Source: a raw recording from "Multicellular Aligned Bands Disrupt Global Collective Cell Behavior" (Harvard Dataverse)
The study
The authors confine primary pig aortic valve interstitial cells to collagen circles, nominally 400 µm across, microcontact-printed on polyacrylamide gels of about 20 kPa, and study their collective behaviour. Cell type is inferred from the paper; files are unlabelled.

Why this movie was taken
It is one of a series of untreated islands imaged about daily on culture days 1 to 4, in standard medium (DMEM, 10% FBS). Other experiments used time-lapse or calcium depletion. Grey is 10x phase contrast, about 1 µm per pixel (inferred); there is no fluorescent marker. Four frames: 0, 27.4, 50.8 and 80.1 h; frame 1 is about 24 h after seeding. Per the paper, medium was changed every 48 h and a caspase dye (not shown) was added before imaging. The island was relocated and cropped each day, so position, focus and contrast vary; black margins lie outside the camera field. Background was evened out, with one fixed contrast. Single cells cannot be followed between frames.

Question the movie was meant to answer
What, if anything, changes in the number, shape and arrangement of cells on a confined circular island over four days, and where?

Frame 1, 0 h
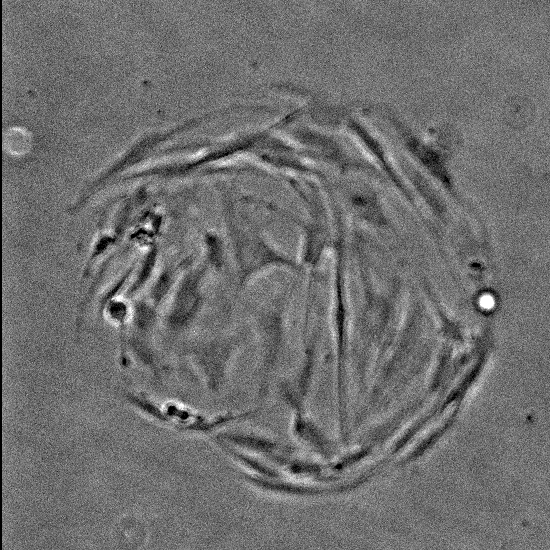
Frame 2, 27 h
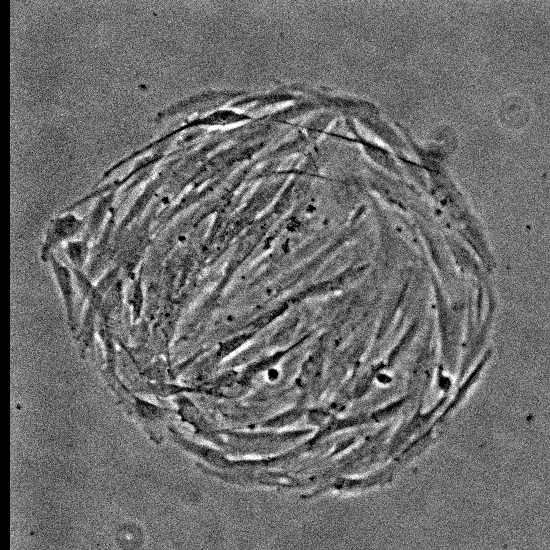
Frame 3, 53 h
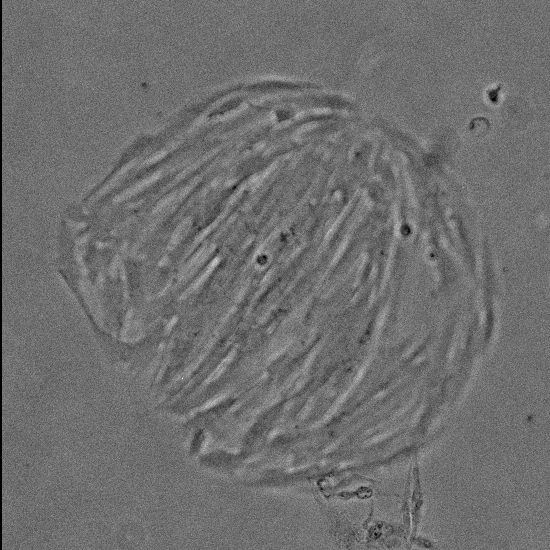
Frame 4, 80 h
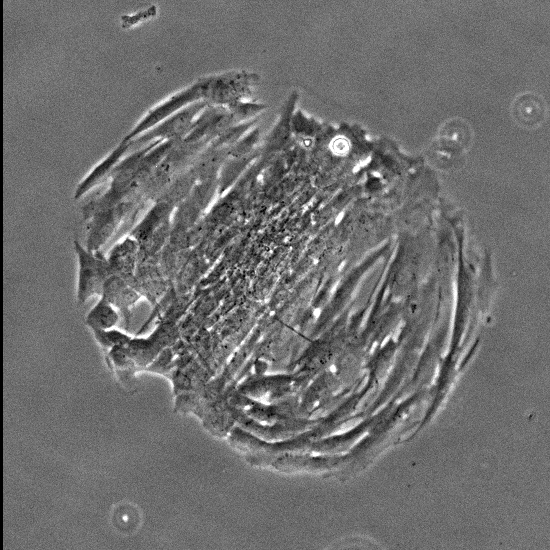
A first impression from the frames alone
The layer fails at the ends of its own alignment axis while edges lined by parallel cells hold. Seen: by 51 h the lower-left border has pulled in and a small step breaks the upper-right rim. By 80 h the upper-right border is flat, ragged and notched, and the lower left is scooped and perforated. The borders whose cells lie parallel to the edge stay mostly smooth. Known: spindle-shaped contractile cells pull mainly along their length, so end-on border cells should load their anchors most. Inference: collective order may set where a confined layer tears, so alignment carries a mechanical cost. Two of three sister islands show a similar inset near one axis end and one does not, so the link is suggestive only.

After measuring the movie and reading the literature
Cell layer retreats at ends of aligned bands
On four small round islands of heart-valve cells, the deepest places where the layer's border had pulled in by day 4 lay near the ends of the direction in which the cells line up, though not every end pulled in and the cause was not tested.

The tests that would show cause (traction, labelled collagen, myosin inhibition) cannot be run on these files. What follows is an association in four islands.

Valve interstitial cells on a round collagen island first ring the edge, then fill the centre and settle on one shared direction. In island 15-1 this axis was not settled on day 1 and lay at 42-54 degrees afterwards. The first reader saw the border fail where the axis meets the rim and hold where cells lie along it.

On day 4 the pattern is plain in 15-1: about 33 px of inset near the axis ends, about -1 px off axis, at every segmentation setting. But the two ends differ. The upper right was covered on day 2 and then lost about 35 px. The lower left was inset by 31 px on day 1, before the axis formed, and deepened little on average, so a print flaw explains its position as well as tension does.

Across all four islands, insets above 25 px occur at 4 of 8 axis ends and 0 of 8 flanks; above 15 px, at 7 of 8 and 1 of 8. At three of those four ends the rim was covered earlier. Half the ends did not fail to that depth, and 8-1 has no clear tear. Rotation tests favour the axis ends for the three sisters alone (p = 0.004-0.023), while no island is consistently decisive alone. Several related tests were run, so these values are supportive, not final.

One part of the reading fails. Cells lying along the edge do not guarantee that it holds: caps of such cells covered the later gaps on day 2 or 3. It is the direction of cells just inside the rim on day 2 that weakly forecasts day 4 inset, negatively in 4 of 4 islands (pooled p = 0.004, sisters p = 0.023).

The likeliest cause is joint pull of the aligned band on its end points. Local collagen weakness, packing geometry and cell loss remain possible. Segmentation or cropping could have shaped the early insets, but not the sharp day 4 notches.

This is probably not new. The source archive includes traction 'with banding'. I could not open the paper, but recall its abstract reporting end-point traction strong enough to detach aggregates. The nearest paper opened shows aligned fibroblast sheets contracting most along their axis once detached (PMC13274700). What may remain is the weak day 2 forecast, which needs many more islands.

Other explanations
1. Missing or weak collagen at some rim sites. About 20% overall, and the leading account of the lower left of 15-1 (inset on all four days). Against it elsewhere: the other three large losses were covered by cells earlier. Weak but present collagen is not excluded.

2. Geometry: aligned cells cannot match a round rim at two poles, so the edge is serrated there without extra load. About 12%; fits the shallow insets of 8-1. Against: 35 px further loss at upper right of 15-1 and open gaps.

3. Death, crowding or loss at medium change. About 5%. The band is granular by day 4, but loss is at ends; the caspase signal is absent from these files.

4. Segmentation, focus, crop or four-frame sampling. Under 3% for the day 4 notches (five settings; visible by eye). Daily frames and cropping could hide regrowth and blur timing, and early insets are insecure.

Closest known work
Nearest overall: PMC10334361 (source; not openable): same islands and bands; by recall, raised end-point traction and detachment.

Nearest opened: PMC13274700 (passages). Same: aligned fibroblast sheets contract more along their axis than across it once detached, and dense sheets tend to peel from the edges. Differs: 3T3 on ridged PDMS, edges cut with a scalpel, no islands, no test of which border fails. Left as new against it: the position of rim loss relative to a self-chosen axis.

PMC11285874 (passages): aggregates on micropatterned polyacrylamide retract protrusions and detach at the boundary; no alignment axis.

PMC10019763 (passages): aligned myoblasts and stationary defects making bilayers; no edge failure in the passages read.

PMC8767198 (search abstract only): calculates alignment and defects of spindle cells in a disc and other shapes; no retraction.

PMC10778193 (passages): same laboratory, valve cell spheroids; nothing on bands in the passages found.

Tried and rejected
My earlier idea that edge-parallel rim cells act as a protective belt: three lost sites had such cells first. Opening 15-2 (not listed). Debris registration. Day 2 to 4 loss in sisters at base setting: 20-1 about +19, 7-1 about +8, 8-1 about -4 px, with poor day 2 outlines; not relied on. Day 4 cell angle against day 4 inset: no link in 7-1 (+0.04). Axis against day 1 or 2 inset: p = 0.12-0.18, so no early link was shown. Reading the source by PMC or PubMed id; PMC10693444 for a citation of it: no match.

